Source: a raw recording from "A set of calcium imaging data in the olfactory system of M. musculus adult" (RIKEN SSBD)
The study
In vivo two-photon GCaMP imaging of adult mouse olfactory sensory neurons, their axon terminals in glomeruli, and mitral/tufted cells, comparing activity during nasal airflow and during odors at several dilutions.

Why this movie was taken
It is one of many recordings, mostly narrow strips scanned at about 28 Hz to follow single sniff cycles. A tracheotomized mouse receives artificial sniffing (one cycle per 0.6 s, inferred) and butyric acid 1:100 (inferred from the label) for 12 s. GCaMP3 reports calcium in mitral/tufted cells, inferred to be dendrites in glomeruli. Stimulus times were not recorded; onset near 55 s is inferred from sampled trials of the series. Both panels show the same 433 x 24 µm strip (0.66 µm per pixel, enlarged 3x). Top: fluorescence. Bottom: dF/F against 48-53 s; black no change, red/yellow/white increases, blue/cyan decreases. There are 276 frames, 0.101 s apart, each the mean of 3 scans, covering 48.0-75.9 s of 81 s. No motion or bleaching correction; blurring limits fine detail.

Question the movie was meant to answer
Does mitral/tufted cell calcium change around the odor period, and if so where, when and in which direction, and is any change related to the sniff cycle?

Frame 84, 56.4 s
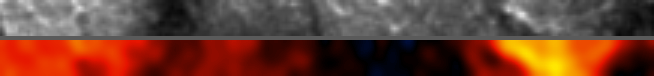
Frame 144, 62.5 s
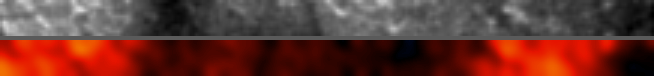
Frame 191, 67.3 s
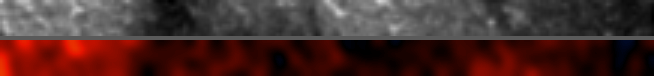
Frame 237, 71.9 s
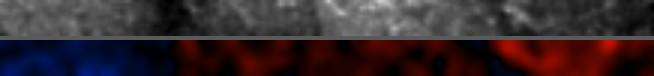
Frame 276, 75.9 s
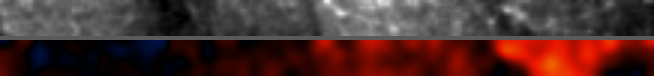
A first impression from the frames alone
Silence after odor, then airflow-locked pulses that grow well beyond the pre-odor ripple. Seen: after the last odor pulse (66.8-67.0 s) the far tufts sit at or below reference with little rhythm until about 69.1 s. Sniff-locked pulses then grow from about 6% to a steady 27-32% by 73 s, about three times the pre-odor swing. Known: simple odor washout should give pulses that shrink. Inference: sensory neurons may recover from adaptation or depolarization block and then answer airflow (or falling residual odor) more strongly. Rebound excitability of the tufts, or loss of presynaptic GABA-B/dopamine inhibition, could do the same. The plateau from 73 s fits continued odor clearance poorly. Because airflow continues, the result looks like a short-lived gain increase in one glomerulus.

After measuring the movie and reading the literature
After odor, sniff pulses return about threefold stronger
When a 12-second smell ends, one odor-responsive patch of nerve-cell branches in a mouse's olfactory bulb pulses only weakly for about two seconds and then, with every artificial sniff, roughly three times more strongly than before the smell, in all four recordings of this one spot; leftover odor has not been ruled out as the cause.

First, the limits. Everything below comes from one glomerulus in one field, recorded four times. No trace of odor or airflow exists, so the cause is untested.

This tracheotomized mouse receives air in a 0.6 s rhythm, and mitral/tufted dendrites ripple with it even without odor. In the far glomerulus, in 4 of 4 movies, each sniff swings calcium by 6-8% before butyric acid. Odor raises it to 85-97%, adapting to about 35%. After offset, mean calcium falls to or below baseline and the ripple weakens to 0.55-0.80 of its former size, so 'silence' overstates it. From about 69 s pulses grow, settling at a 20-22% swing, 2.4-3.3 times the pre-odor swing (2.65-3.81 by fit). Peaks after 72 s are flat or fall slightly.

The display did not create this. Absolute brightness in the other panel gives ratios of 2.59-3.68, the image barely moves, and averaging a constant pulse could vary single cycles by at most 1.57 times. The excerpt does limit it: only seven seconds before odor and nine after are visible, so the duration is unknown.

The change is not private. The bright patch, dim middle and right edge rise 1.2-2.1 times, while the left glomerulus, the strongest sniff-locked odor responder, is suppressed and its ripple falls to 0.61-0.79.

Airflow or leftover odor? Relative to the bright patch, pulses come at +27° before odor, -62° late in odor and about -10° afterwards, in this order in 4 of 4 movies. Late-odor and post-odor pulses are similar in size yet about 85 ms apart. An unchanged ripple plus the usual odor response does not fit; the pre-odor-timed part must be 1.85-3.2 times larger across the references and clocks tried. That leans toward increased gain for airflow. Against it, an odor-timed part remains in every fit, odor phase may vary with concentration, and the other regions' rises suit lingering odor or changed flow. I give gain about 40% and residual odor 38%. Peripheral recovery, presynaptic disinhibition and tufted rebound cannot be told apart.

The first reader's observation is confirmed apart from the silence and its confinement to one glomerulus; the reading as a short-lived gain increase is only partly supported.

The likely source, Iwata et al. 2017, could not be read. The nearest paper opened, PMC13066794, establishes suppressed ON glomeruli and lasting OFF patterns in mouse. What is left as new is an ON glomerulus that weakens, then follows each sniff more strongly at a shifted phase. Deciding tests: photoionization at the nose, pausing sniffing during the plateau, a dilution series, and imaging sensory axons.

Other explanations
1. Residual butyric acid at a low level, driving a sensitive glomerulus as it recovers from adaptation or block (about 38%). For: this glomerulus has the largest initial response and adapts most, from 85-97% peak to about 35%; dim middle and bright means stay 2-7% above baseline; an odor-timed part persists; peaks fall slightly after 72 s in 3 of 4 movies. Against: little decay by 75.9 s, and a phase about 50° from the odor phase, which moved only about 15° while the response fell by more than half. A different phase at low concentration is not excluded.

2. Changed airflow after the odor valve closes (about 10%). For: rises in bright, middle and right edge in 4 of 4 movies. Against: it would not alone give threefold growth in one glomerulus and a reduction in the left one, and the bright patch keeps its clock within about 8°.

3. Rebound or disinhibition within the bulb, including release from the silent left glomerulus (about 10% as the whole cause; overlaps with the favoured reading). For: left is suppressed while far rises. Against: left is already suppressed at 68 s, when far is weak.

4. Motion, bleaching, averaging or display (below 2%). Against: shift at most 0.1 native pixel; both panels agree; 4 of 4.

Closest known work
Nearest opened: PMC13066794 (2026). Mouse mitral/tufted dendrites in glomeruli, and locust neurons: odor offset gives long-lasting OFF activity anticorrelated with the ON pattern; ON glomeruli are suppressed and glomeruli suppressed by odor can rebound. Same: post-odor suppression of an ON glomerulus (left here) and lasting after-activity. Left as new: an ON glomerulus that dips, then follows each sniff more strongly, with amplitude and phase measured per cycle; not described in the passages read.

PMC3761593 (Patterson et al. 2013, 'odor afterimage'): could not be opened; known only by title and citations. It may contain such cases.

PMC3578271 (opened): OFF calcium responses in juxtaglomerular neurons. Different cells; transient.

PMC4585128 (opened): after 30 s odor, responses to odor are reduced for minutes, attributed to the periphery. Opposite direction, tested with odor and not airflow.

PMC7378796 (opened) and PMC13116878 (opened): sniff-locked and airflow-driven activity. Same basic ripple; no post-odor gain in the passages read.

PMC8474650 (opened): adaptation within the bulb; no post-odor airflow gain in the passages read.

PMC4672005, PMC11521970, PMC8369031 (opened): adaptation, odor-evoked potassium current and a review; nothing matching in the passages read.

PMC4299258 (receptor-dependent airflow sensitivity): could not be opened.

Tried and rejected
- First negative colour scale (0.36) left a non-zero baseline and was replaced by 0.24; negative values in the a check plot are too deep.
- Top-panel dF/F near 100% is inflated by the unknown black level. Absolute swings from that panel do not need it and give the same post/pre ratio.
- 'Silence': rejected as worded. The ripple is 0.55-0.80 of pre-odor at 67.6-68.9 s.
- 'One glomerulus' only: weakened. Bright 1.21-1.34x, middle 1.31-1.80x, right edge 1.17-2.06x.
- Simple return of the odor response: not supported by phase.
- Unchanged ripple plus usual odor response: not supported by decomposition, with or without the bright-patch reference.
- Frame averaging: a simulated constant sharp pulse, averaged over one displayed frame, gives a per-cycle swing varying at most 1.57x with a CV of 9%, too small and too irregular for a sustained 2.4-3.8x.
- The 54.7 s swing value in a check is odor onset, not a sniff pulse.

